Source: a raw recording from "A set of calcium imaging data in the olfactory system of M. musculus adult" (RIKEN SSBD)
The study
In vivo two-photon GCaMP imaging of sensory neurons, their axon terminals in glomeruli, and mitral/tufted (M/T) cells in adult mice, comparing activity during nasal airflow and during odors at several dilutions.

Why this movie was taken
It is one trial of a concentration series (1:100 to 1:8100, plus a no-odor blank). This trial is the 1:100 mixture containing benzaldehyde; name and dilution are inferred from a file label and proportions are unknown. The mouse is tracheotomized, with artificial sniffing at one cycle per 0.6 s (inferred). GCaMP3 reports calcium in M/T cells (dendrites in glomeruli, inferred). Both panels show the same 509 x 24 µm strip, 0.66 µm per pixel. Top: fluorescence, fixed contrast, lightly smoothed. Bottom: dF/F against the mean of 48-53 s, blurred by 4 µm: black no change, red +30%, yellow +80%, white +150% or more, blue -25%, cyan -50%. There are 207 frames, 0.106 s apart, each the mean of 3 scans, from 48.0 to 69.8 s of a 73 s recording. Stimulus times are not recorded; odor onset at about 55 s is inferred from other trials and may not be exact. There is no motion or bleaching correction, so tissue shifts can mimic signal changes; detector offset is not subtracted.

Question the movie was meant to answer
Does M/T cell calcium change during this odor trial, and if so where, when and in what direction?

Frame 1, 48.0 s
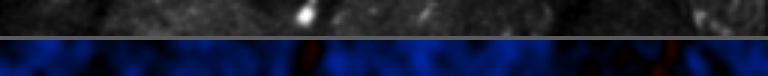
The strip crosses the input layer of the olfactory bulb, where sensory axons carrying the same odorant receptor converge on a glomerulus and release glutamate onto the apical dendritic tufts of mitral and tufted cells. These output neurons relay the signal to cortex, while periglomerular and other interneurons inhibit them and the sensory terminals, so an odor can raise activity in one glomerulus and suppress it in another. GCaMP3 reports calcium entering M/T cells with synaptic drive and spiking, smoothed over hundreds of milliseconds. Airflow alone can drive them, since some sensory neurons respond to mechanical stimulation, and the trial asks what a strong benzaldehyde mixture adds to that rhythm.

No odor is expected yet. Mottled, moderately bright stretches are probably dendritic tufts of several glomeruli, separated by dim gaps that may be vessels or poorly labelled tissue; the one compact, very bright body could be a soma or thick dendrite. Calcium across most of the tufts lies modestly below its 48–53 s average, while the dim region stays near zero. The tufts are therefore probably in a trough of ongoing, perhaps sniff-locked, activity rather than odor-inhibited, although a small focus shift could also lower the signal. Faint increases at the bright body and in dim tissue are weak evidence of activity.

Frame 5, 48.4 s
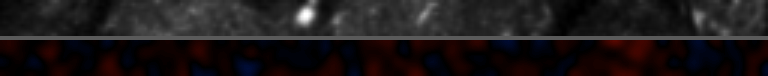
The M/T tufts go through a brief, shallow rise and fall in calcium, as expected if each artificial sniff drives a small volley of sensory input even in odorless air. The signal climbs from its trough to slightly above the 48-53 s mean within about 0.2 s. The tuft region just beyond the bright body leads, and most of the strip follows about 0.1 s later. By 48.4 s most tufts are back near average, with a weak excess remaining mainly in the dim tissue.

The timing could fit part of one 0.6 s cycle, but a single swing cannot establish a rhythm. The drop within about 0.1 s is fast for GCaMP3, whose decay usually takes hundreds of milliseconds, and the dim tissue brightens too, so a small focus shift could contribute. The bright body shows no clear rise with the tufts, which makes its earlier faint increase unconvincing as activity.

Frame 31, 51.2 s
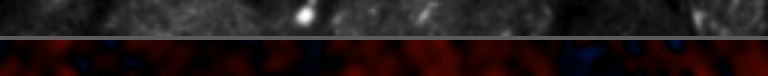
The M/T tufts keep swinging around baseline without a lasting change, now clearly in time with the artificial sniff. Their calcium peaks at about 48.8, 49.5, 50.0, 50.6 and 51.3 s, with a low midway between each pair, a period of 0.6 s. The middle tufts swing roughly 9% either way. Sensory neurons fire with the airflow even without odor, at least partly because they sense its mechanical force (PMC7378796). Each pulse therefore probably sends a small volley to the glomeruli, followed by decay and local inhibition.

The tufts just beyond the bright body swing most, while the dim tissue swings only about 2% and peaks roughly 0.1 s later, so it can be falling when they rise. That argues against a uniform brightness change. Sideways tissue movement at the sniff rate stays below 0.1 µm, though a small focus shift remains possible, especially at the deepest dip, over a thin process. The bright body stays nearly steady. No odor-like response has appeared; this is the swing that any odor effect must exceed.

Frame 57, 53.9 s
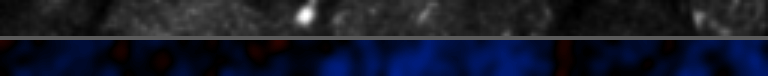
The M/T tufts are still following the artificial sniff, with no sign yet of an odor response. Their calcium falls below average at 51.6 and 52.1 s, rises at 52.6 and 53.0 s, then drops again by 53.9 s. Folded onto a 0.6 s cycle, the 53.0 s rise matches the phase of the 51.2 s peak, the 51.6 s low matches the earlier troughs, and 52.1 and 53.9 s fall at the same low phase. This strengthens the case for airflow locking, though not for its cause: a sensory volley followed by decay and inhibition would fit, and so would movement at each breath.

The tufts just beyond the bright body again dip most at 53.9 s, including the thin process, while the bright body barely changes. That low is no deeper than at 51.6 s, so it should not be read as odor suppression. Glomeruli probably differ in airflow drive, but a thin positive band at the edge of the dim tissue suggests slight tissue shift too.

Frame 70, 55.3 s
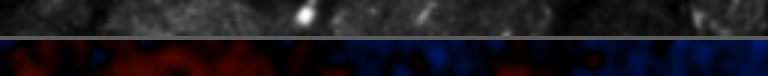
The M/T tufts complete two more airflow-phase swings and then, around the inferred odor onset, begin to diverge from one another. Calcium rises across most tufts at 54.3 and 54.9 s and falls at 54.6 and 55.1 s, spacing that fits the 0.6 s cycle and stays within the earlier modest range. At 55.3 s the large tuft region before the bright body rises alone, while tufts beyond it remain slightly low and the bright body shows no clear change.

Two cycles earlier, at 54.1 s, the bias was reversed: the tufts just beyond the bright body were mildly raised and the first region was mixed. This phase-matched switch could be the first odor-driven input to glomeruli whose receptors bind the mixture, with the others receiving less drive or more inhibition. It is still only one frame, no larger than baseline swings, and uneven tissue shift could contribute. A response would need to persist or grow through the next trough.

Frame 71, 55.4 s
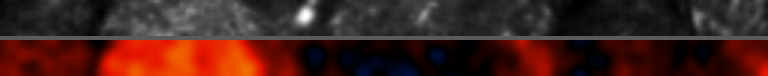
The M/T dendrites of one glomerulus now respond strongly, at the time the odor is expected. In the large tuft region before the bright body, calcium jumps within about 0.1 s from a weak rise to roughly 30-45% above baseline, well beyond any earlier airflow swing. The rise fills the region nearly evenly and stops at its borders, and the raw tuft texture brightens in place, so tissue shift cannot explain it. This supports the first hint at 55.3 s as the leading edge of the response.

Probably, sensory axons whose shared receptor binds a component of the mixture fire together, and their glutamate depolarizes sister M/T tufts, opening calcium channels; external tufted cells may amplify this. Odor may not be the whole stimulus: in this series' no-odor blank the same glomerulus also rises, but only about half as far and roughly half a second later, so residual odor or an airflow change could add to the drive.

The tufts just beyond the bright body remain near or slightly below baseline. Weaker rises of about 12-14% in the tissue before the first glomerulus, at the far end of the middle tufts and at the strip's far edge may be smaller inputs, but still need to persist.

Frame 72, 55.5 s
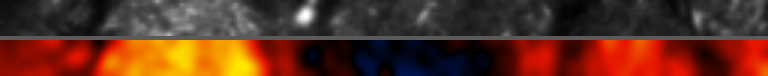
The odor stimulus now recruits M/T dendrites beyond the first glomerulus, with a different delay in each place. The dim tissue toward the far end goes from a weak, patchy rise to about 20-40% above baseline within about 0.1 s, one frame after the first glomerulus jumped, and the far-edge tufts strengthen too. The first glomerulus keeps climbing to roughly 50-75%.

The dim region is therefore probably not just vessel or unlabelled tissue, as first suggested, but a sparsely labelled or slightly out-of-focus glomerulus; its low baseline makes a small absolute gain look large. The lag could reflect receptors with lower affinity for the mixture, whose axons take longer to drive M/T cells to threshold within the sniff, though this region also trailed its neighbors slightly before the odor.

The middle tufts beyond the bright body stay near or just below baseline while their neighbors on both sides rise. This is the phase at which each earlier airflow pulse lifted them 6-10%, so one pulse's rise is missing. Lateral inhibition through interneurons, or reduced sensory drive, could have cancelled it.

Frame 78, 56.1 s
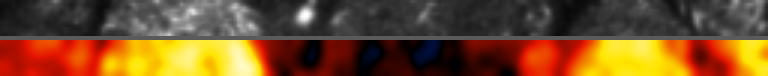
The odor response outlasts the first sniff and builds on the next, as sensory volleys add calcium before M/T dendrites clear the previous load. The first glomerulus nearly plateaus until 55.7 s, then steps up to roughly 75-115% above baseline by 56.0 s, about one airflow cycle after its initial jump. GCaMP3's slow decay probably helps bridge the gap.

The dim far tissue climbs through that trough to about 60-105%, and its dome-like outline emerges in the raw signal, supporting a weakly labelled glomerulus. Its steadier climb suggests prolonged or later sensory input. Tissue before the first glomerulus instead loses about half of its 20% rise at 55.7-55.8 s, then regains 30%, so its drive is more strongly sniff-modulated.

The middle tufts dip about 10%, no deeper than their usual airflow low, then rise to about 6% above baseline at 56.0 s, inside their pre-odor range. Their airflow volley was thus lost only on the first odor pulse and returned on the second, as a brief inhibition would allow; they show no sustained fall below baseline. The bright body remains steady.

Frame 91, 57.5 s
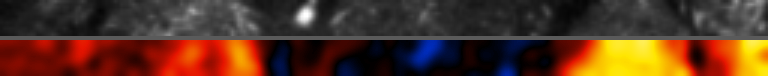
The glomeruli now part ways: M/T dendrites in the first lose calcium while those in the dim far glomerulus and far-edge tufts stay strongly active. The first glomerulus holds until about 56.5 s, then falls from roughly 75-115% above baseline to about 10-50% by 57.5 s, with the side nearest the bright body lasting longest. It falls in steps, holding while its neighbors are in their sniff trough and dropping as they rise. The far glomerulus drops to about 55% at 56.4 s, recovers, and reaches about 100% at 57.3 s.

Odor removal alone cannot easily explain such opposite courses. More likely, the first glomerulus's strongly driven sensory neurons adapt, or periglomerular GABA cuts their release, while input to the far one is sustained.

The far glomerulus's deep dip shows it is also sniff-modulated, so my "steadier climb" was overstated. A small ring-like structure beside it, possibly a cell body, fades from about 40% to near baseline. The middle tufts swing with airflow and peak about 10% up at 57.3 s, but their thin process stays roughly 10-15% dim without moving sideways appreciably. It also dims at 1:300 and 1:900 but not in the blank, so that dendrite may lose calcium, unless odor shifts the focus.

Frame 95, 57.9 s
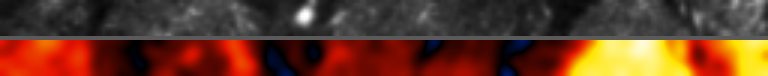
The first glomerulus keeps losing calcium and has fallen out of step with its neighbors. The middle tufts reach a low at 57.6 s and are about 12% above baseline by 57.8-57.9 s, the same phases as their pre-odor low and peak, so the airflow rhythm continues. On that pulse, M/T dendrites before the first glomerulus climb from about 10% to 25-40%, and the far glomerulus reaches roughly 80-125%.

The first glomerulus does the opposite: it holds near 30% at their trough, then drops to about 15% as they rise, its side nearest the bright body going from about 55% to 30%. Before the odor it peaked with the middle tufts; now its small crest comes about 0.2 s earlier in the sniff. It shifts earlier by a smaller amount at every other dilution, but hardly in the blank, so odor probably drives its sensory neurons earlier in the airflow cycle. A strip-wide focus shift would not follow these borders.

The sniff-locked rise on both sides further weakens odor removal as the cause of the decline. Adaptation of strongly driven sensory neurons or GABA feedback onto their terminals remains likely; M/T calcium alone cannot separate these from inhibition of the M/T cells themselves.

The middle tufts' rise is only slightly above ordinary airflow drive, and the bright body stays steady.

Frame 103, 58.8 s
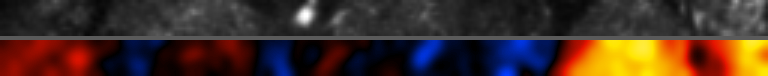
The sniff-driven input continues through one more cycle, and the first glomerulus's odor response has nearly ended while the far glomerulus stays strongly active. M/T calcium in the tissue before the first glomerulus falls to about 15% above baseline at 58.2-58.3 s, returns to 25-45% at 58.5 s, then falls again. The middle tufts go low and high with it, repeating the previous peak one 0.6 s cycle later at about 14%, a little above their pre-odor 6-10%.

The first glomerulus instead slides to near baseline, dipping slightly below on its side away from the bright body. It is somewhat higher at 58.3 s than at the neighbors' 58.5 s peak, so its weak rhythm keeps the early phase it showed one cycle before. Early sensory drive cut short by local GABA feedback could produce that.

The far glomerulus pulses from about 80% to an average near 107% and back to about 70% at 58.8 s; that drop is its usual sniff trough, so its input persists undiminished. The zone of middle tufts beside it dips about 10-15%, at the usual trough phase but already from a lower mean than before the odor; lateral inhibition is possible, but focus shift remains plausible there.

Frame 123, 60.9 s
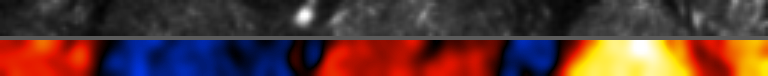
The first glomerulus has gone from a spent response to a lasting dip, while its neighbors still take a volley with each sniff. Comparing matched phases three cycles apart, its M/T calcium is mixed around zero at 58.8 and 59.1 s but about 10-15% below baseline at 60.6 and 60.9 s. Its own sniff rhythm fades out by about 59.5 s, while at 60.9 s tissue before it reaches about 25-40% and the far glomerulus roughly 80-135%. Bleaching or strip-wide focus drift would not follow these borders. Since baseline includes airflow-driven calcium, sensory adaptation or GABA feedback may now block even that drive, or the M/T cells may be inhibited directly. In other mice, M/T suppression is nearly always matched by reduced glutamate input (PMC8059884), which favors a cause upstream of the M/T cells.

The middle tufts peak at about 20%, above their earlier airflow range. The no-odor blank rises about as much at this time, so odor need not be the cause.

The narrow dim zone beside the far glomerulus now stays low even at peaks. It also falls at 1:300 but stays above baseline in the blank and the weaker dilutions, so lateral inhibition or lost input is more likely than displacement alone. The tissue has slid only about 0.6 µm toward the first glomerulus, producing the opposite changes at the bright body's edges.

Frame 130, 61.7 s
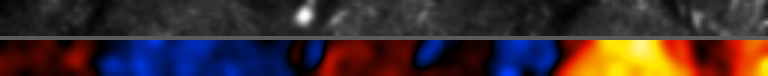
The odor-driven volleys continue for another cycle, but they now weaken, most clearly in the tissue before the first glomerulus. M/T calcium there falls from about 30% above baseline at 60.9 s to 13% at 61.1 s, regains only about 24% by 61.4 s, and sinks to about 8% by 61.7 s. Both peak and trough are lower one cycle on. The far glomerulus's peak also slips, from about 110% to 100%, the middle tufts' from 21% to 17%, and at 61.7 s both are lower than at the same phase one cycle earlier. A loss shared by separate glomeruli fits fading odor better than adaptation of a single input, though one cycle could be variation.

This tissue and the middle tufts start rising together at 61.3 s and peak at 61.4 s, so the airflow timing itself is unchanged.

The first glomerulus stays about 10-15% low at every phase with no sniff rhythm left; the early-phase modulation it kept as its response faded has gone. The persistent opposite edges of the bright body come from a small lasting displacement, about 0.6 µm toward the first glomerulus, rather than activity.

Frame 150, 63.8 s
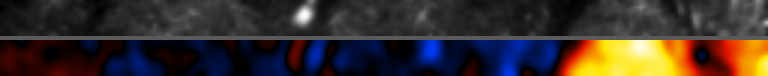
The odor's added drive drains away from most M/T tufts, leaving airflow swings, while the far glomerulus dips and then rebounds. At matched sniff peaks, tissue before the first glomerulus falls from about 22-24% above baseline at 61.4 s to near zero at 62.0 s, and the middle tufts from about 17% to slightly below zero. Their troughs at 62.4 and 63.0 s reach about -7% and -16%, so the rhythm continues at a lower level.

This near-simultaneous loss makes odor removal around 61.5-62 s likely; the series' other trials, including the blank, decline at about the same time. The far glomerulus sinks to about 53% at 61.9 s, its lowest since 56.0 s, yet its peaks are back near 100% by 62.7 s and hold there to 63.9 s, so it seems to be driven anew, perhaps by residual odor through sensitive receptors or by a rebound after odor. Such persistence shrinks at each weaker dilution and is absent in the blank.

The first glomerulus regains a sniff rhythm from about 62.6 s: it still falls to about 10% below baseline at troughs but reaches near zero at peaks, so its airflow drive is returning. The middle tufts' thin process dips deepest, to about -30%; displacement contributes there, but it had already dimmed before the tissue moved appreciably.

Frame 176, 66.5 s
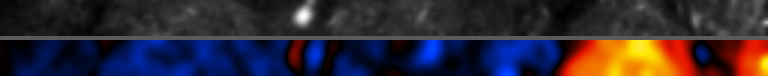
The M/T network settles into airflow-driven pulsing as the far glomerulus's odor response slowly declines. Far-glomerulus calcium at sniff peaks eases from about 100% above baseline at 63.9 s to 80% at 65.7 s, and its troughs from about 70% at 63.6 s to 60% by 66.5 s. That is far slower than GCaMP3 decay, so its sensory axons are probably still driven, perhaps by lingering odor, with adaptation also possible.

The first glomerulus keeps the rhythm it regained: its M/T tufts stay about 10% low at troughs but return to about -5% or better at peaks, unlike the flat suppression at 61 s. Its mean does not climb further here, so its recovery so far consists mainly of the returning airflow drive, as release of feedback inhibition or adaptation would allow.

The middle tufts peak at only about 2-4% above baseline between 65.0 and 66.3 s and fall to about -11%, still a little below their pre-odor swing. Their thin process remains low relative to them. The tissue has slid about 1.4 µm toward the first glomerulus, which explains part of this dip, but the process itself also remains dimmer than before the odor, so a fall in its calcium or a focus shift is still possible.

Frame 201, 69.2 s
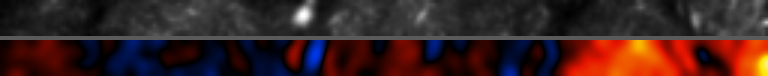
The M/T network is back to airflow-driven pulsing almost everywhere, while the far glomerulus's odor response keeps draining. Far-glomerulus calcium at sniff peaks eases from about 74% above baseline at 66.8 s to 60% at 67.5-68.1 s and 51% at 68.7 s, and its trough also falls, from about 60% at 66.5 s to 42% at 68.4 s. Sensory drive is probably fading as lingering odor clears or the receptors adapt. The far-edge tufts decline more slowly, so inputs do not fade equally, but the bright spot holding steady at the very end of the strip is a structure carried into view by slow tissue displacement.

The first glomerulus recovers slightly, its troughs becoming a little shallower, from about -10% to -8%, and its 69.2 s signal patchy around zero. This fits slow release of feedback inhibition or sensory adaptation, though the gain is small. The tissue before it and the middle tufts peak at only about 6-10%, within the pre-odor airflow range.

The tissue now lies about 1.5 µm nearer the first glomerulus than before the odor, so the fixed dips beside the bright body and along the thin process's old position mainly mark displacement; the process itself is slowly brightening back.

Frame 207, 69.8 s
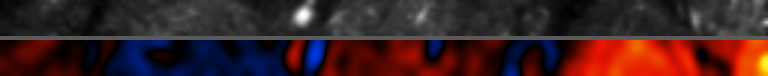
The M/T network ends the record on one more airflow cycle, with each region still carrying a different aftermath of the odor. The middle tufts fall from about 10% above baseline at 69.3 s to 7% below at 69.6 s, then recover fully by 69.8 s. The tissue before the first glomerulus follows. A drop this quick is fast for GCaMP3, so a small breath-locked focus shift could add to the sensory volley, but sideways movement with the sniff stays below 0.1 µm and the swing matches the one before odor.

The far glomerulus recovers little with them: its M/T calcium goes from about 43% above baseline to 31% at the trough, reaching only about 34% at 69.8 s. Its residual drive is probably still fading, through odor clearance or adaptation, but remains far above airflow level.

The first glomerulus swings weakly and stays about 5% low at 69.8 s, no higher than at 69.2 s. The slight recovery I reported is therefore unconvincing. Lingering adaptation or inhibition is plausible, but the same glomerulus also runs a few percent low for much of this late period in the no-odor blank, so slow drift may account for what remains.

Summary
In each glomerulus, sensory axons sharing one receptor excite M/T dendrites, while local interneurons can restrain both axon terminals and M/T cells. From 48 to about 55 s, M/T calcium swings up to about 10% either way with a 0.6 s period, locked to the artificial sniff; sideways movement at that rate is below 0.1 µm, though focus shift is not excluded. At 55.3-55.5 s one glomerulus, then a dim, probably weakly labelled one and the far-edge tufts, rise abruptly, while the middle tufts miss one airflow peak. The first glomerulus averages about 90% above baseline at 56.0-56.5 s, falls stepwise with its sniff-locked crest about 0.2 s earlier than before, reaches baseline by about 59 s and lies 10-13% below it at 60.4-62 s without rhythm. Tissue before it keeps pulsing until about 61.4 s, when the added drive fades almost everywhere. The dim glomerulus dips at 61.9 s, rebounds to peaks near 100% until about 64 s, then declines to about 35% by 69.8 s. The middle tufts mostly follow airflow. Adaptation, presynaptic GABA feedback and lingering odor could produce these courses; M/T calcium alone cannot separate them.

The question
Yes: M/T calcium changes, and the movie answers this clearly for increases but only partly for decreases. Increases begin at 55.3-55.5 s in the first glomerulus, the dim far glomerulus, the far-edge tufts and, more weakly, tissue before the first. They far exceed the pre-odor swings. But the no-odor blank of this series also rises, from about 55.4 to 61.5 s, by roughly 40-45% in both glomeruli and 20% in the middle tufts, so timing alone does not prove an odor response; leftover odor or an airflow change may contribute. What the blank lacks is the larger peak, the first glomerulus's fall below baseline by 61 s, its earlier sniff phase, and the far glomerulus's persistence after 62 s. The reversal at 60-62 s follows glomerular borders and appears more weakly at 1:300 but not at weaker dilutions, so it is probably real. Drift of about 1.5 µm, mostly after 59 s, explains the opposite edges of the bright body, but not the thin process's dimming from about 56 s. Without stimulus records or repeats, odor specificity, true latency and offset stay uncertain.

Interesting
1. The first glomerulus peaks, then falls below baseline while its neighbors remain sniff-driven. At weaker dilutions it stays above baseline and rises again after about 62.5 s, which it does not do here. In other mice, glomerular glutamate input adapts more at higher concentrations and M/T suppression usually mirrors reduced input (PMC8059884), and 30 s odor habituation arises mostly in the sensory neurons (PMC4585128). I am fairly confident of the reversal, not of the cause. Imaging axon terminals alongside M/T dendrites, with GABA-B blockade, would test it.

2. The far glomerulus stays active well after the other added responses fade near 62 s, and this persistence shrinks with dilution: near 64 s about 85% at 1:100, 60% at 1:300, 30% at 1:900 and almost nothing at 1:8100 or in the blank. Residual odor on a sensitive receptor fits, but M/T activity may outlast its input. A photoionization detector, terminal imaging and a switch to clean air would separate these.

3. The far glomerulus's large rise trails the first's by about 0.1-0.2 s in this trial and all three weaker ones compared, without clearly lengthening on dilution, and the first glomerulus's sniff crest moves earlier in each. Odor may therefore change when in the sniff each glomerulus is driven. Confidence is moderate, given 0.1 s sampling and one trial per dilution. Faster line scans over repeated, sniff-aligned trials would test it.

